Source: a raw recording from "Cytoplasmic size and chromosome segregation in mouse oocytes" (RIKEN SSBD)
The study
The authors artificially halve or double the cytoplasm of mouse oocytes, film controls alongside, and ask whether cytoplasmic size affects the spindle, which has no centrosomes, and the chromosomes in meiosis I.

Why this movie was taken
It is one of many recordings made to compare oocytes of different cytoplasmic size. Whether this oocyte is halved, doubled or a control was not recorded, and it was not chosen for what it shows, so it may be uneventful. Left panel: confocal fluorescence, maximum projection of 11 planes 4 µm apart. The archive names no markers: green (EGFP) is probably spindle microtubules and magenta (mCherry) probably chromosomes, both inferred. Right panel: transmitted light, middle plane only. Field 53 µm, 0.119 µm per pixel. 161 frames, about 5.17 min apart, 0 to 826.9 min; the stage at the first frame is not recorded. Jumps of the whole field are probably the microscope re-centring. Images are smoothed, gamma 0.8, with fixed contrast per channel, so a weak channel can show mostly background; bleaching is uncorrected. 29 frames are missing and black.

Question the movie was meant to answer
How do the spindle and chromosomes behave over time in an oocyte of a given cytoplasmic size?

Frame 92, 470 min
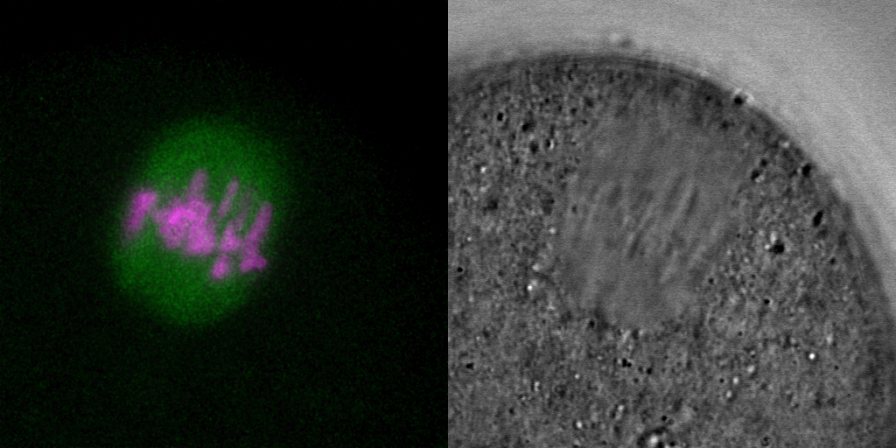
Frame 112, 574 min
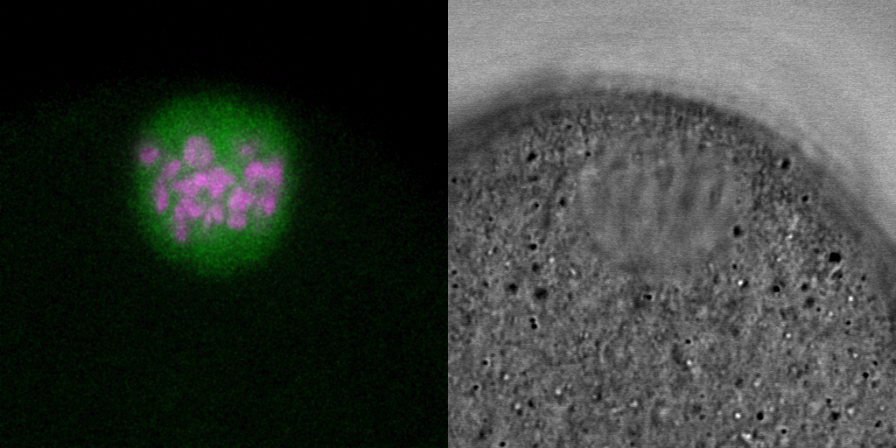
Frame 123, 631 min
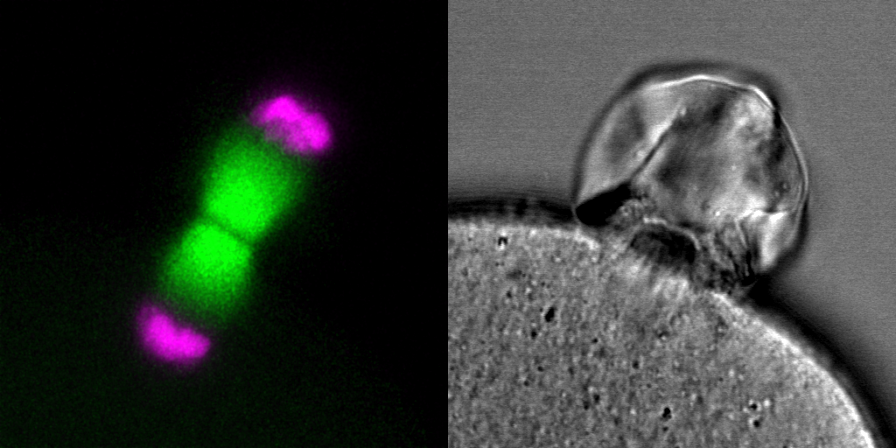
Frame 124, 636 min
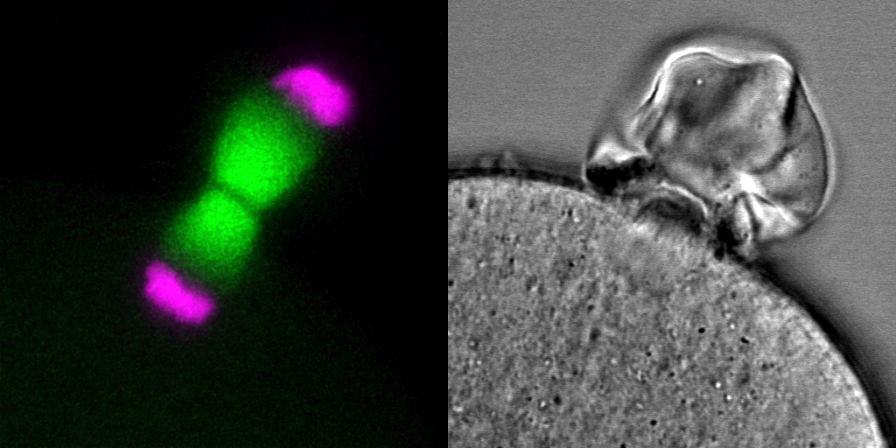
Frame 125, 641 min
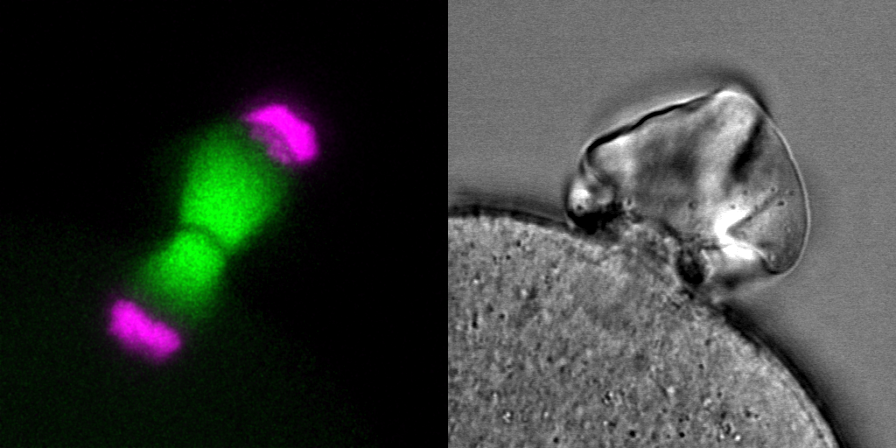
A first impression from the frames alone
A rounded bivalent stays at the band's edge for over an hour, yet anaphase starts. Frames: one rounded body sits apart at the same corner of the band at 517, 563, 574 and 589 min, while many neighbours look like rods along the spindle. Homologues separate at 594-600 min, and notes record a dim body between the sets at 605 min, gone by 615 min. Knowledge: the mouse oocyte checkpoint tolerates some poorly attached chromosomes, and dilution by a large cytoplasm could weaken it, which is what the study asks. Inference: this bivalent may have lacked stretch or stable biorientation at anaphase and may be the 605 min body. A rod seen end-on at the spindle margin would look the same, and identity between frames is not certain.

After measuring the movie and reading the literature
Round chromosome pair at the plate's edge
In one egg cell, a compact chromosome pair sits at the rim of the chromosome plate for about 80 minutes before division, but tilt of the spindle can account for most of its apparent displacement, and whether it was wrongly attached could not be tested.

What could not be done comes first: there are no unprojected stacks and no kinetochore or checkpoint marker, so whether this bivalent lacked tension is untested.

In meiosis I each pair of homologous chromosomes (bivalent) is pulled towards both poles and stretches. The first reader saw one rounded body apart from the plate for over an hour before anaphase, and suggested a bivalent without stable attachment that then lagged.

The body is real. It is in 14 of 14 decoded frames from 506 to 589 min and has 3-5% of the chromosome signal, as one of 20 bivalents should. It is compact: aspect ratio 1.03-1.26 in the 10 frames where it stands alone, against about 3 for three clear rods of similar area. A rod seen end-on should be a smaller spot, and the spindle is never estimated to tilt enough to make one, so that rival is weak.

Its position is less telling. Until about 548 min it lies at the rim within about 1 µm of the plate's midline; only from about 553-563 min is it on the cortical side, by 2 to 4 µm. A rim body on a tilted plate projects off the midline, and the maximum projection hides depth. After the most that tilt could give is subtracted, about 1 µm remains in each of the four late frames. In three this is within error of zero; in frame 111, a view close to edge-on, it stays positive at 0.1-2.0 µm. A slight late displacement is therefore likely, and goes against a pure tilt account. Roundness may mean no stretch, but also a small or ring-shaped bivalent.

The link to the dim body at 605 min is weak. That body has about one homologue's signal (85 against a mean of 96; the bivalent had 132-208) and lies 1.8 µm from the spindle axis, whereas the round body was 7-8 µm out. A rotation could hide a connection. By 615 min both sets are compact.

Rim bodies appear in 3 of 3 sister movies, with similar tilt-corrected offsets, but in none is one seen still separate just before anaphase; L30's is in line with the plate by then. Oocyte size is unrecorded, so cytoplasmic dilution cannot be tested.

In print the general point is established: 15% of control mouse oocytes have a misaligned chromosome 30 min before anaphase (PMC7125192), and the source abstract reports size-dependent anaphase with misaligned chromosomes. The likeliest reading is an ordinary compact bivalent at the rim of a tilted plate, at most slightly displaced.

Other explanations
1. Unstretched or poorly bioriented bivalent at anaphase onset (the first reader's), about 30%. For: round with about the same projected area as stretched rods; late drift; frame 111. Against: excess offset of about 1 µm is near the model's error; roundness also fits a ring or small bivalent. Needs a kinetochore marker; not run.
2. Ordinary rod seen end-on, about 5%. Against: a rod 5 µm long and 5-6 µm2 in area is some 1.5 µm wide and would give a spot near 2 µm2 (blur would enlarge it somewhat), and estimated spindle tilts of up to 41° shorten a parallel rod only to 0.75 of its length.
3. Different bodies at different times, about 5%. Against: same corner in 14 of 14 decoded frames, gaps of one frame only.
4. Separate claim, that the 605 min body comes from this bivalent: about 15% for one homologue, under 5% for the intact bivalent. Against: about half the intensity, and 1.8 instead of 7-8 µm from the axis. For: spindle rotation between 594 and 605 min is not excluded.
5. Noise, display or repeated frame: unlikely; the body moves with the plate and has 3-5% of chromosome signal, as one of 20 bivalents should.

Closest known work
NEAREST, opened: PMC7125192 (passages): one or several chromosomes off the plate 30 min before anaphase I in 15% of control mouse oocytes (21% in another control set) and 48% of extra-soft ones, which still enter anaphase on time. Same: an off-plate chromosome does not stop anaphase. Differs: clear misalignment scored in many oocytes; here one body barely beyond tilt. Left as new: nothing beyond one more possible instance.
PMC12457643 (passages): with reduced KIF11, outer-region bivalents fail to stretch; in controls all stretch without spatial bias, though merotelic attachments prefer the outer region. Same: an unstretched-looking outer bivalent. Differs: kinetochores marked, mutant. Its control result counts against unstretched outer bivalents being normal.
PMC3898714 (passages): the meiosis I checkpoint responds weakly to a few misaligned or achiasmate chromosomes.
PMC3220673 (passage): argues for a robust checkpoint; a single bivalent in an oocyte half keeps it active.
PMC10965688 (opened): no passage matched.
Source paper (abstract only): misaligned anaphase entry depends on cytoplasmic size.

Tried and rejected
Rod seen end-on: unlikely on area and tilt. Intact bivalent as the 605 min body: unlikely on intensity and position, with the caution that planes 4 µm apart can dim a body lying between them. Automatic picking of the 605 min body in a check took a tip of the upper set and was redone in a check. Automatic rim-body detection in other movies misses bodies touching the band, so its counts are not rates. The tilt subtraction was first run at one setting and suggested 0-1.1 µm; varying radius, thickness and axis widened the late range to about -0.6 to +2.0 µm and showed that frame 111 stays positive. That result goes against a pure tilt account and lowered my confidence in it. 
PROJECTION: the maximum projection discards depth, so it can itself create the apparent displacement of a rim body, hide a long axis pointing in depth, and change apparent brightness. It cannot create the body. Missing frames (106, 109, 114, 119) hide part of the sequence, including 610 min.

